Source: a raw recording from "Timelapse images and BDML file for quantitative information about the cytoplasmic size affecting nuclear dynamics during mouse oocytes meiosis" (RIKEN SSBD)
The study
The authors follow live mouse oocytes with normal, experimentally halved or doubled cytoplasm through meiosis I by 3D confocal time-lapse, to test how cytoplasm size affects the acentrosomal spindle and chromosome alignment.

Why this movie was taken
It is one of a set of recordings, across the cytoplasm sizes, made to track kinetochores (the file name says KTtracking). This oocyte is listed as having doubled cytoplasm. Magenta: chromosomes (H2B-mCherry). Green: kinetochores (2mNeonGreen-CENP-C). Single panel, 53 µm field around the chromosomes, smaller than the cell; 0.133 µm per pixel. 121 frames, 3 min apart, 0 to 360 min from the first frame; the time of nuclear envelope breakdown is not recorded, and only part of meiosis I may be covered. Each frame is a maximum projection of 29 planes 1 µm apart, lightly smoothed and shrunk, with fixed contrast per channel, so depth is lost. The spindle is unlabelled and may be seen side-on, tilted or end-on. The files were reversed to play forward (order inferred). Whole-field shifts may be microscope re-centring (inferred), not cell movement.

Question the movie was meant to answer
How do chromosomes and their kinetochores move and become arranged over time during meiosis I in an oocyte with doubled cytoplasm?

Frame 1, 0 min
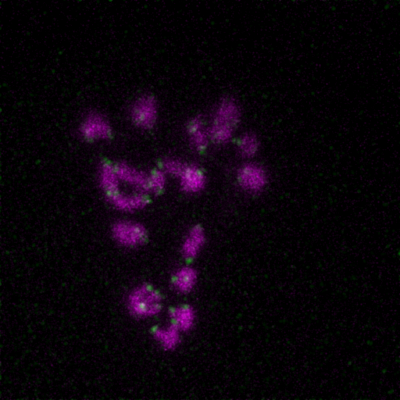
A mouse oocyte in meiosis I has 20 bivalents, each a pair of homologous chromosomes held together by chiasmata and cohesin. Each homologue carries two sister kinetochores that normally act together, so that homologues, not sisters, are pulled apart. From other work, the oocyte has no centrosomes: microtubules grow from many acentriolar organizing centres and around the chromosomes, and motors sort them into a bipolar spindle over hours. Kinetochores make and correct attachments until the bivalents line up at the equator with homologous kinetochores facing opposite poles. Doubling the cytoplasm tests whether this machinery still gathers and aligns the chromosomes in a larger volume, where spindle components and checkpoint signals may be scaled or diluted.

The bivalents are now condensed but not aligned. H2B-mCherry marks separate compact bodies scattered over roughly 25 by 35 µm, with no plate or common axis. CENP-C spots sit in pairs or small groups at their edges and ends, marking the centromeres, and point in varied directions. The ring-like group may be one bivalent with chiasmata near both ends, or several overlapping in projection. This fits a stage soon after nuclear envelope breakdown, before a bipolar spindle has organized the chromosomes, though neither event is visible here.

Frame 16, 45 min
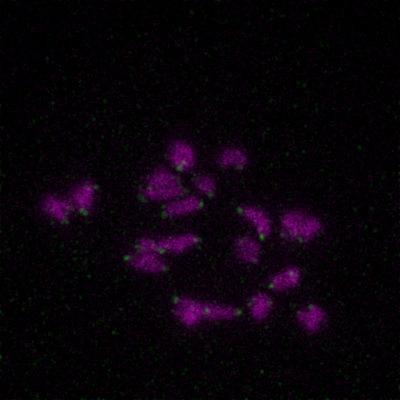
The bivalents are being reoriented and some opened out, but not yet gathered. The clearest case is a U-shaped bivalent that appears by 15 min with CENP-C at both tips: its arms spread into a shallow arc by 36 min, and what is probably the same bivalent is nearly straight at 45 min. Its homologous kinetochores are probably being drawn apart by microtubules while chiasmata hold the homologues together, although rotation into view could contribute. Several neighbouring bivalents now also lie as roughly parallel rods with kinetochores at opposite ends, suggesting a local shared axis, while others remain compact or point elsewhere.

From about 30 min the chromosomes surround a sparsely occupied centre, perhaps because a growing microtubule mass pushes them to its surface, as in other mouse oocytes. Their spread is now about 38 by 26 µm, with no plate. The ring-like group was overlapping bivalents, since it separated by 6 min.

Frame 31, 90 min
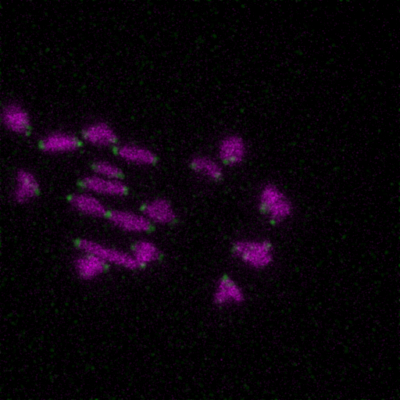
A bipolar spindle has probably taken hold, and the bivalents are biorienting before they form a plate. From 54 min the central rods lie nearly parallel, tilting together slightly by 66 min, and by 90 min about ten carry CENP-C at opposite ends along this axis. They are staggered over roughly 14 µm, so biorientation is running ahead of alignment. One bivalent is drawn out to about 9 µm, consistent with opposing pulls resisted by chiasmata.

Recruitment continues at the edges: an outer bivalent with both kinetochores on its inner side at 54 min becomes a two-ended rod by 75 min, and a compact one joins the central group by 84–90 min. Others remain beyond both ends of the group, with kinetochores mostly facing inward and arms trailing outward. They are probably attached to the nearer pole, perhaps sitting behind it. One separates further from the rods after 66 min, so gathering is not uniformly inward.

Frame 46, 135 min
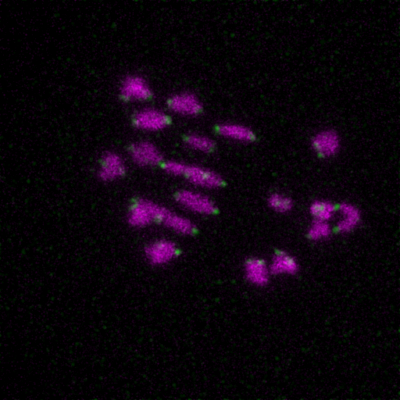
The oocyte keeps two chromosome populations apart: a bioriented central group and a set stranded beyond one end of it. About ten central rods still hold CENP-C at opposite ends, so tension persists, but they remain staggered over roughly 12 µm and congression has barely advanced.

The stranded bivalents rearrange without joining, and the gap does not close. By 135 min one is a U with both kinetochores facing inward and its arms trailing outward. A smaller bivalent between the two sets, two-ended at 90 min, has both kinetochores turned away from the rods by 114 min, so it probably lost opposing attachments. Because these kinetochores face one another, a pole probably lies between them, holding both homologues of each bivalent.

At the opposite end, the two outliers stay put until 126 min, then move about 1.5–3 µm closer to the rods by 135 min. One now shows CENP-C on two sides, suggesting recruitment. Larger cytoplasm might contribute to this slow, uneven gathering, but one oocyte cannot show that.

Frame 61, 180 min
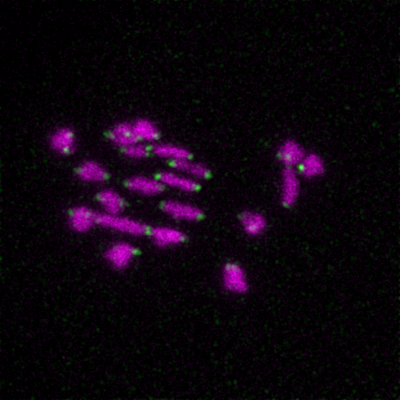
The spindle is recapturing stranded bivalents one at a time, probably through repeated loss and remaking of kinetochore attachments. The small bivalent that had turned both kinetochores away shows CENP-C at opposite ends again by 144 min, and lies among the rods by 165 min. One of the lower pair becomes two-ended at 150–156 min and follows by 165 min, while its partner stays behind with both kinetochores on one side. Biorientation seems to precede entry, as expected if opposing pulls drive congression.

Gains can also be lost: at the opposite end, a bivalent two-ended until 156 min has both kinetochores facing inward by 165 min and shifts outward by 174 min, probably held by the nearer pole.

Three bivalents remain clustered far off. One is a rod perpendicular to the main axis by 174 min, possibly pulled between separate foci of a broad or split pole. The central group narrows from about 22 to 17 µm across, perhaps as the spindle tightens or tilts, but its staggering persists and no plate has formed.

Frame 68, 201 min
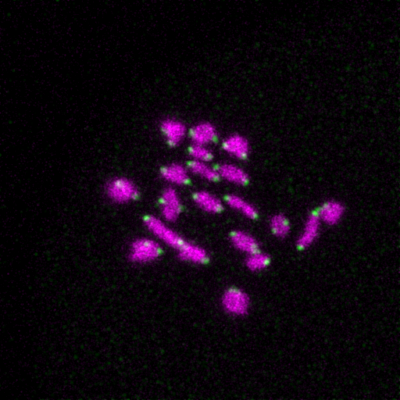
The spindle is probably tipping into depth, so part of the gathering seen now is only apparent. The kinetochores of the bioriented rods come closer together in projection, from about 5.2 to 3.8 µm, the bodies become more compact and their H2B signal brighter, and groups at both ends close on the rods at once. This is expected if the shared axis leaves the image plane, although reduced tension could contribute. The rods also turn together by about 15°.

One far-cluster bivalent detaches from its two partners and approaches to about 6 µm from the nearest rod, down from 13 µm, with CENP-C apparently on two sides by 201 min. This is more than the rods' shortening predicts, so some real movement is likely. At the opposite end, the farthest outlier closes from roughly 9 to 4 µm between 186 and 198 min with its kinetochores still inward, which tilt could largely explain.

The upper bivalent of the lower pair shows CENP-C on two sides at 189–192 min and reaches the rods by 195 min, so biorientation again seems to precede entry. Contact is still reversible: a bivalent touching the rods moves outward, its kinetochores now facing inward. The rods remain staggered over about 12 µm, without a plate.

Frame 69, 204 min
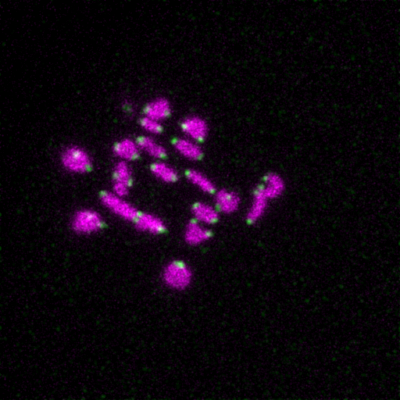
The spindle probably tips further into depth, so the approach of its stranded bivalents is hard to separate from foreshortening. The rods' kinetochore spacing drops again, from about 3.4 to 3.0 µm in four followed rods, and they turn by about another 5°. An upper bivalent that lay beyond the rods with both kinetochores inward vanishes except for faint CENP-C. It has probably passed out of the imaged depth, as expected if that end of the spindle swings along the viewing direction.

The leading far-cluster bivalent closes from nearly 6 to between 3 and 4 µm from the nearest rod's centre and now almost touches it. Its two partners follow by roughly 1–2.5 µm, and the perpendicular one keeps its CENP-C at opposite ends. At the other end, the lower-left outlier slips about 2 µm outward relative to the rods with its kinetochores still inward, as expected if the nearer pole holds it.

The lower-pair bivalent again shows CENP-C on two sides, so the single clear signal at 201 min probably reflected overlap with its neighbour. The group's joint displacement of about 6.5 µm is probably re-centring. The rods remain bioriented and staggered, without a plate.

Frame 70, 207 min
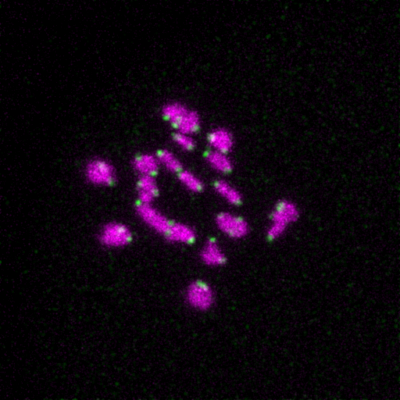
The spindle now brings the leading far-cluster bivalent right up to the central group, at least in projection. It closes from about 3.3 µm to under 2 µm from its nearest neighbour, and the two overlap. Its CENP-C can no longer be assigned with confidence, so biorientation there is unproven. Its two partners follow by roughly 1.5–2.5 µm after allowing for the shared displacement of about 4 µm, which is probably re-centring again.

Nearby, the lower-pair bivalent slips outward by about 1.5–2 µm despite keeping CENP-C at two corners. Two separate kinetochores therefore do not guarantee balanced pulling; both may be attached toward one side.

The rods keep CENP-C at opposite ends, only about 3 µm apart in projection, and turn by about 10°. Together with their neighbours they outline an open oval with few chromosomes inside. This fits an oblique view of bivalents arranged around a tilted spindle, like the prometaphase belt described in mouse oocytes (PMC12457643). Two neighbours that now lie almost end to end may therefore be separated in depth, and need not be sliding away from a plate. The upper bivalent's return beside the top one supports my reading that it had been cut off in depth.

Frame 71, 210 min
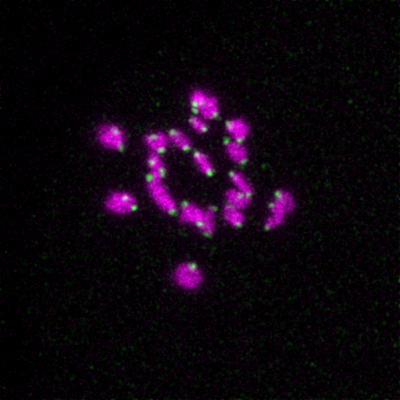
The spindle recovers the lower-pair bivalent that had just slipped out, so its outward move was a brief excursion, not a lasting loss. Its centre closes from about 5 to 2.5 µm from the nearest rod and the two now overlap. Its CENP-C spots lie at opposite ends of a straighter body, so opposing attachments are probably pulling it in.

The overlapping leading far-cluster bivalent and its neighbour now appear as two bodies, which close up against the adjacent rod. Their spots remain too crowded to prove biorientation. The two trailing partners approach by another 1–1.5 µm in projection.

The whole chromosome set also turns by roughly 10°, on top of a shared shift that is probably re-centring. The line joining the two opposite-end outliers turns the same way by a similar or slightly smaller amount, kinetochores still inward, as expected if they are carried with the spindle, although rotation of the whole oocyte could do the same. The rods' kinetochore spacing stays near 3 µm, so the spindle is probably still steeply tilted. The open, staggered array may be an oblique view of a belt, and whether the set is truly tightening cannot be judged.

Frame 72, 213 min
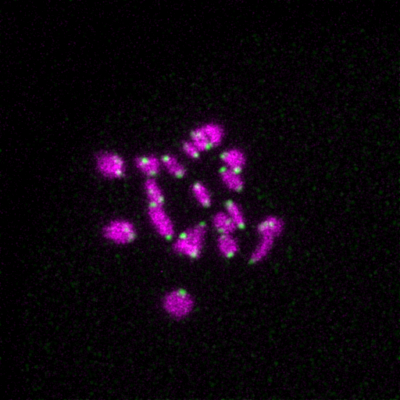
The spindle's chromosome set shrinks slightly again in projection, but the rods shorten with it, so the spindle may be tilting more instead of tightening. Kinetochore spacing in four followed rods averages about 2.5 µm, down from 2.9 µm. After discounting a shared shift of about 4 µm, probably re-centring, the lower-pair bivalent moves in by a further 1.5–2 µm and now overlaps its neighbour, so its recovery has held. Overlap leaves only three clear CENP-C spots for the two, but one remains at each bivalent's upper end.

The leading far-cluster bivalent slips inward past the adjacent rod by about 1.4 µm, uncovering that rod with CENP-C at both ends. Its own spots appear on two sides, so biorientation is plausible but unproven. Its trailing partners approach by about 1 µm. The perpendicular one looks longer, with one kinetochore at its outer tip, from tension or rotation into view; the compact one's kinetochores lie toward the group.

Individual rods turn by up to about 10°, but in different directions, while the array as a whole and the opposite-end outliers barely turn. This points to local rearrangement, not rotation of the oocyte. Those outliers still face inward, and no plate can be recognised.

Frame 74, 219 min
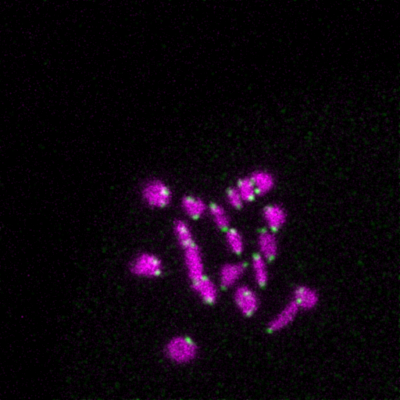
The whole chromosome array turns while still seen obliquely. Rods, far-side partners and opposite-end outliers rotate together by about 14°, mostly after 216 min, on top of a shared shift of about 8 µm that is probably re-centring; the rods themselves turn somewhat more. Because the outliers orbit too, rotation of the whole spindle or oocyte fits this interval better than purely local realignment.

The lower-pair bivalent and its neighbour separate into two bodies, each with CENP-C at opposite ends, so biorientation there is now better supported, although one lies oblique to the shared axis. The leading far-cluster bivalent slides about 3 µm toward that side's margin and is probably hidden over its neighbour; its attachments remain unproven.

Several rods now lie end to end in files around a sparse centre. Their kinetochores are only about 3 µm apart in projection, against about 5 µm at 180 min, so the spindle is probably tilted and the files may be neighbours in a belt seen at an angle. Real staggering along the axis could still add to them. Far-side gathering pauses: the perpendicular partner holds position and the compact one slips out by about 1 µm. The outliers still face inward.

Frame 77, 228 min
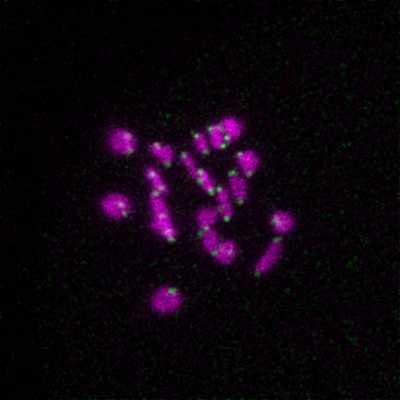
The spindle rearranges its bivalents locally, while net gathering stalls. At the far-side margin, where one body lay, a compact bivalent and a narrow rod now separate, bringing the count to about 20. This supports the earlier suspicion that one bivalent was hidden there. The rod appears to carry CENP-C at both ends, but contact with neighbours leaves those spots, and the oblique bivalent's attachments, uncertain.

Central bioriented rods draw together end to end in projection: one leaves its side-by-side neighbour after 225 min and joins a diagonal file, closing from about 5 to 4 µm from the next rod. Two rods in the opposite-end file overlap more, shortening it by about 1 µm. The rods still show only about 3 µm between kinetochores, so the spindle is probably still tilted and these neighbours may lie at different depths.

Stranded bivalents come no closer overall. The compact far-side one swings around its two-ended partner, its kinetochores still toward the group, and the opposite-end outliers still face inward. The array as a whole hardly turns, while some rods swing back by up to about 15° and others stay put, so whole-spindle rotation alone cannot explain this interval. No plate can be recognised.

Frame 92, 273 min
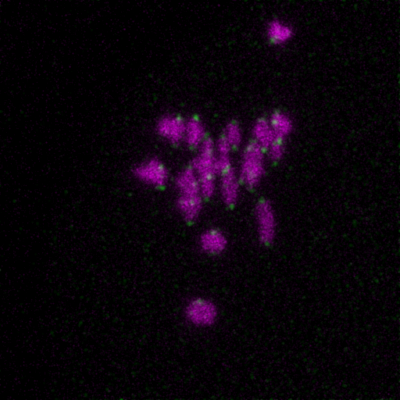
The spindle probably swings back toward the image plane and its bioriented bivalents now form a rough band. Kinetochore spacing recovers from about 3 µm to nearly 5 µm by 237–249 min, and the rods turn by another 20° or so onto one axis. Rods that lay in files become largely side by side by 252–264 min. Most centres span about 8 µm axially, still too staggered for a finished plate, and part of this improvement may come from the better view.

Between 228 and 252 min, an upper bivalent that overlapped the group's margin appears about 12 µm away from it. It is probably not newly lost. Its two kinetochores stay together facing the group, like the outlier that passed out of depth at 204 min, and its distance from the rods resembles that at 180 min, so untilting probably reveals it beyond that pole. Overlap at 207–213 min leaves this identity uncertain. A compact lower bivalent also separates by 243 min and remains outside; the farthest lower outlier gains no ground.

Recapture continues: another lower bivalent leaves, shows CENP-C at both ends, then rejoins by 273 min. The compact far-side partner has probably joined the band; its two-ended companion turns along the axis and approaches from about 11 to 7 µm.

Two "opposite-end" outliers now lie beside the band, their CENP-C spots spaced along the axis on the inner side and arms outward. They are probably bioriented at its rim, weakening my view that a nearer pole held them.

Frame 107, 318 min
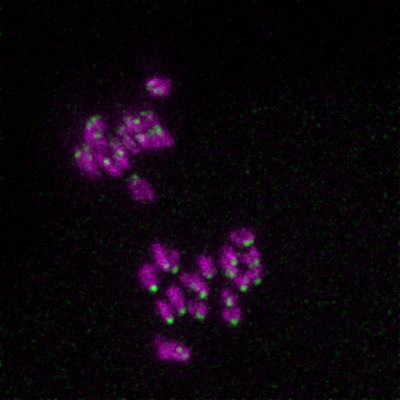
The oocyte has entered anaphase I with two bivalents still unaligned. First, congression nearly finished: the compact lower bivalent and the two-ended straggler joined the band by about 288 min, leaving a bent, uneven plate at 303 min. The first homologues part at 309 min, and by 312 min nearly every aligned bivalent has split. This abrupt, synchronous release fits APC/C activating separase, which cleaves arm cohesin. The two sets move from about 11 to 21 µm apart in the next 6 min, with CENP-C leading most clearly in the lower set and arms trailing. One homologue lags behind the upper set.

Neither outlier visibly sends a homologue across. Each set instead closes on its nearer outlier, whose kinetochores had faced the band, supporting a pole between them. Both homologues of each outlier will probably go the same way, risking aneuploidy. The checkpoint did not prevent anaphase despite these misaligned bivalents. Meiosis I is known to proceed with a few misaligned bivalents, because several tensionless kinetochores are thought to be needed to block it (PMC3898714). The large cytoplasm could weaken the signal further, but this single cell cannot show why.

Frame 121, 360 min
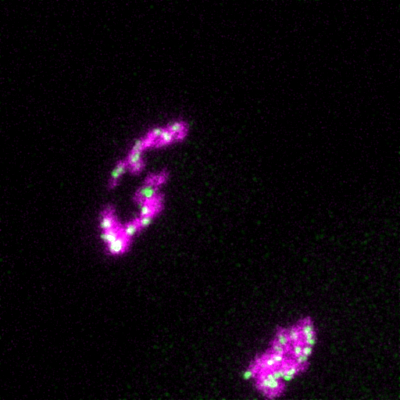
The oocyte completes homologue separation and moves into late anaphase or telophase I. The sets part from about 21 to 29 µm by 333 min, then stay near 30 µm, so most poleward movement ends within about 20 min of the first split. The lagging homologue, its kinetochore leading, rejoins the upper set by 333 min. Each outlier is absorbed whole by its nearer set, supporting my prediction that both its homologues travel together. Because one goes each way, both sets could hold 20 chromosomes yet be aneuploid.

The sets then reorganize differently. The lower one packs into a dense mass by 345 min, with many kinetochores still on its outward face. The upper one opens into a ring by 339 min, perhaps around microtubules, then elongates and splits into curved strands by 360 min, partly through tilt. One set probably enters the polar body and the other remains for meiosis II, but without a membrane marker neither fate nor cytokinesis is shown.

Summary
In this mouse oocyte in meiosis I, unlabelled microtubules, presumably a spindle built without centrosomes, pull on homologous kinetochores while chiasmata hold each bivalent together. At 0 min the bivalents lie scattered without a common axis. By 45 min some are stretched, and by 90 min about ten carry CENP-C at opposite ends along a shared axis, so biorientation has begun. Alignment lags far behind: the rods stay staggered over about 12 µm to 180 min, and stranded bivalents are captured, lost and recaptured, probably as attachments are remade. From about 190 to 230 min the spindle probably tips into depth, because kinetochore spacing in the rods falls from about 5 to 3 µm and recovers by 237–249 min. Gathering and end-to-end files seen then are partly effects of viewing angle. The rods pack into a band by 273 min and form an uneven plate by 303 min, leaving two outliers. Homologues first part at 309 min and nearly all are split by 312 min, as expected when separase cleaves arm cohesin; the sets are about 29 µm apart by 333 min. Each outlier joins its nearer set apparently whole, risking aneuploidy. The sets still lie about 30 µm apart at 360 min.

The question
The movie answers this partly. For this oocyte, the order is clear: scattered bivalents (0 min), stretching and biorientation (45–90 min), prolonged staggering with uneven, reversible gathering (135–180 min), a tilted view that hides true progress (about 190–230 min), a band (252–273 min), an imperfect plate (303 min) and anaphase (309–333 min). Biorientation precedes the plate by more than three hours, and two bivalents are unaligned at anaphase. Depth is lost in projection, so crowded kinetochores, tilt and some bivalent identities remain uncertain, especially at 207–213 min. Poles and attachments are inferred because the spindle is unlabelled. Two normal oocytes and one halved oocyte in the same set gather their bivalents into one group with no distant outlier in view, but their fields are smaller, they stop before anaphase and none is timed from a recorded nuclear envelope breakdown. Whether doubled cytoplasm causes the slow, incomplete alignment therefore cannot be judged.

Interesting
1. The two outliers probably have different histories. One was apparently two-ended at 75–156 min, lost that state by about 165 min and then stayed beyond one end of the spindle; its jump away from the group at 228–252 min probably reflects the spindle untilting. The lower one was apparently never gathered. Attachment loss and failed capture could therefore both cause misalignment. Moderately sure, since overlap at 207–213 min interrupts the track; 3D tracking with labelled microtubules and poles would test it.

2. Anaphase began despite both outliers, and each joined a different set (309–336 min). Checkpoint signalling may have been too weak, since several tensionless kinetochores are thought to be needed to block meiosis I (PMC3898714), or their attachments may have satisfied it. The timing is clear; whole-bivalent co-segregation is likely but unproven. Mad2 and securin reporters, then chromosome identification in the egg and polar body, would test both points.

3. After anaphase, one set packs densely while the other opens into a ring, then curved strands (339–360 min). This may reflect polar-body and egg fates, or different microtubule surroundings. The difference is fairly clear, though tilt contributes; its meaning is a guess. Membrane and tubulin markers in 3D would test it.

